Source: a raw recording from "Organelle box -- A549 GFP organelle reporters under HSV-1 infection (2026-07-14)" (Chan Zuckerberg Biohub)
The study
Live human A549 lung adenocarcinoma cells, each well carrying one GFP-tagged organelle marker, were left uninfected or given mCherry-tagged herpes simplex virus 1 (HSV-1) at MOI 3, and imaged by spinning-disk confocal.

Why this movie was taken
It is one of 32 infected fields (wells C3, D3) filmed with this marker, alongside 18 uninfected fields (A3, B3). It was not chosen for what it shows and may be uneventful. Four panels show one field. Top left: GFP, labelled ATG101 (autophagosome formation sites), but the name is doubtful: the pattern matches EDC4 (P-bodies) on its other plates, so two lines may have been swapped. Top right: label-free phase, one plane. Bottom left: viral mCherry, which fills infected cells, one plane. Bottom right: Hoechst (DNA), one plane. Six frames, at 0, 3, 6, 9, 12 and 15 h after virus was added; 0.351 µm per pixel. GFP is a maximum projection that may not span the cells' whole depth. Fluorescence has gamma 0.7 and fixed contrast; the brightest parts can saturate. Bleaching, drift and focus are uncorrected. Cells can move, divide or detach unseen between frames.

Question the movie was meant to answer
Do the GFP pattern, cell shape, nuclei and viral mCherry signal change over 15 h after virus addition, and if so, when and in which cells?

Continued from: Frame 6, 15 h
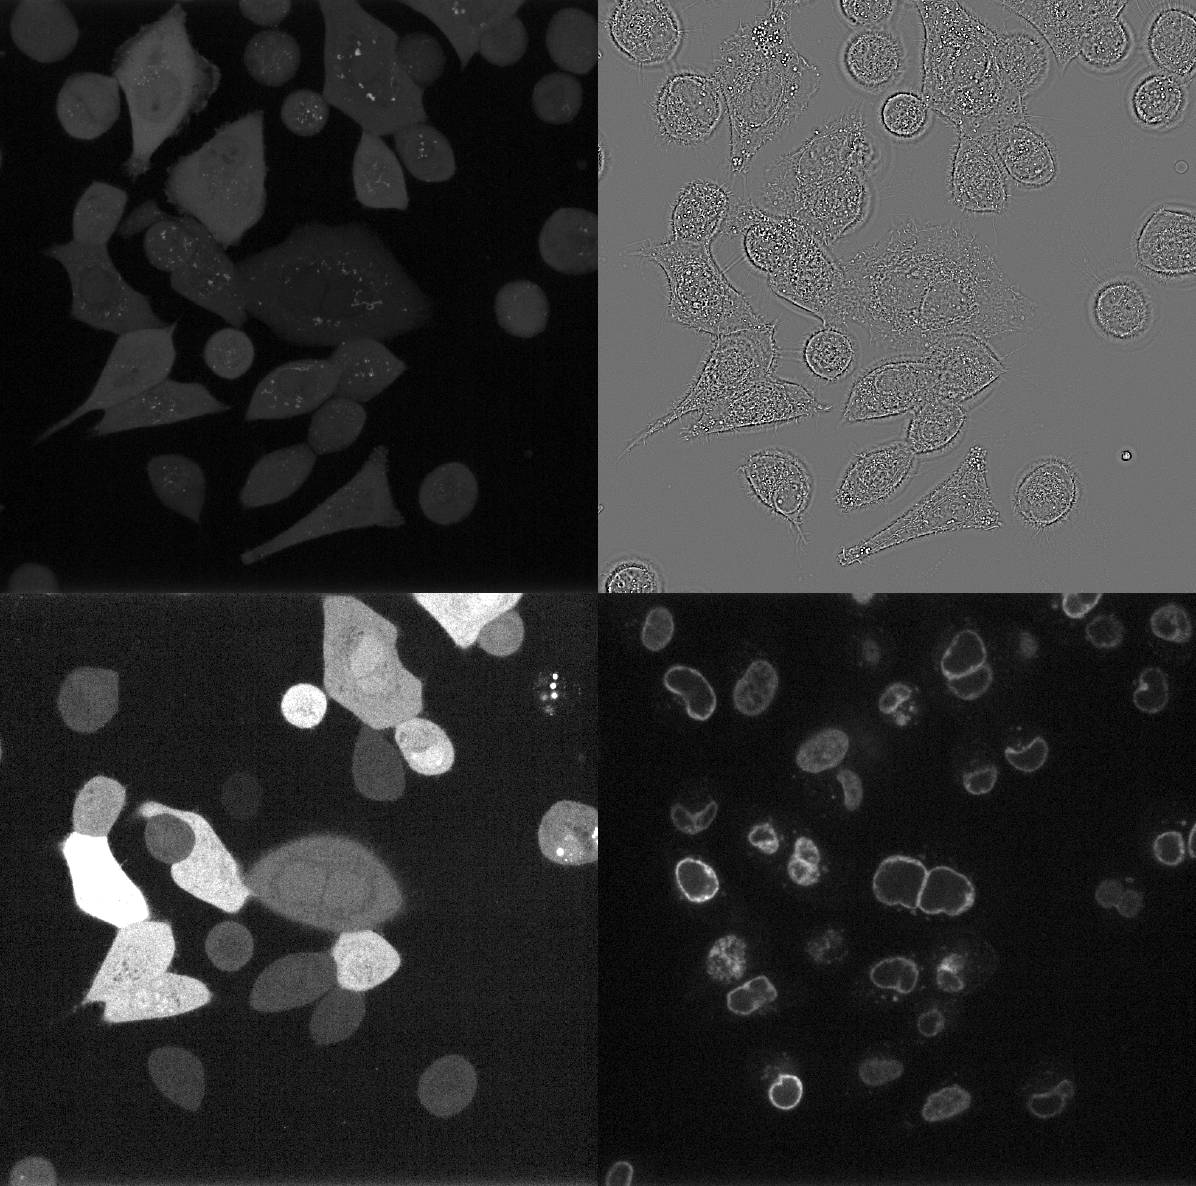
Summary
HSV-1 delivers its DNA to the nucleus, builds replication compartments there, and redirects the cell to make viral proteins. These A549 cells began as a spread, motile sheet and showed no mCherry at 0 or 3 h. One cell died, apparently by apoptosis, by 3 h; it was already rounded at 0 h, so the virus is an unlikely cause. At 6 h at least four cells were mCherry-positive, two with chromatin clearly pushed to the nuclear rim, and many neighbours had begun to round. About a dozen cells were clearly positive at 9 h and about two dozen at 15 h, as early positives brightened and new ones kept appearing. By 12–15 h most positive nuclei were hollow or coarsely clumped, probably because replication compartments displaced host DNA. The sheet shrank from about two thirds of the field to little over a third as cells rounded or retracted, though some strong expressers stayed elongated. Diffuse GFP fell by almost half. GFP puncta persisted, coarsening in some infected cells. Several cells, both spread and rounded, stayed negative. No cell was seen dividing, whereas uninfected fields show occasional divisions.

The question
The movie largely answers it. mCherry is absent at 0 and 3 h, appears at 6 h and rises through 15 h, and margination develops mainly in cells that are or become positive. Rounding increases from 6 h. In three uninfected fields cells instead spread from about half the field to over three quarters, with no sustained general rounding and no hollow nuclei, while two other infected fields shrink by half. Retraction therefore goes with virus exposure, even though some retracted cells lack mCherry. Diffuse GFP dims in positive and negative cells here but shows no net loss by 15 h in uninfected fields, so bleaching alone is unlikely; host shutoff is a plausible cause. Puncta thin out early in uninfected fields too, so that loss is not specifically viral. Late coarsening is limited to a few infected cells; in the binucleate cell it follows a dip at 6–9 h and does not exceed the brightness seen at 0–3 h. The marker's identity remains unresolved.

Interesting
1. Margination can precede detectable mCherry. In the binucleate cell, one nucleus was partly hollow at 9 h and both were fully so by 12 h, when mCherry first showed; one rounded cell followed the same order. Nuclei sharing cytoplasm may therefore receive or activate viral genomes separately. The order rests on a few cells and on this reporter's sensitivity; the cause is a guess. Test: frequent imaging with ICP4 or ICP8 labels, with a viral polymerase inhibitor.

2. GFP puncta coarsen, and some elongate, late in a few infected cells while the diffuse protein falls. Altered P-bodies or stalled autophagosome formation could explain this, depending on the marker. Confidence is moderate for the change and low for the mechanism. Test: genotype the line, co-stain DCP1A and LC3, and compare vhs-null and ICP34.5-null viruses.

3. Two GFP-bright, spread cells stay mCherry-negative with textured nuclei through 15 h while infected cells surround them, but a third rounded by 12 h and turned faintly positive at 15 h. The two may have escaped virus, silenced it or resisted it, or simply be late; so few cells cannot link this to GFP level. Test: label incoming genomes, stain ICP0, and relate initial GFP to outcome across all fields.

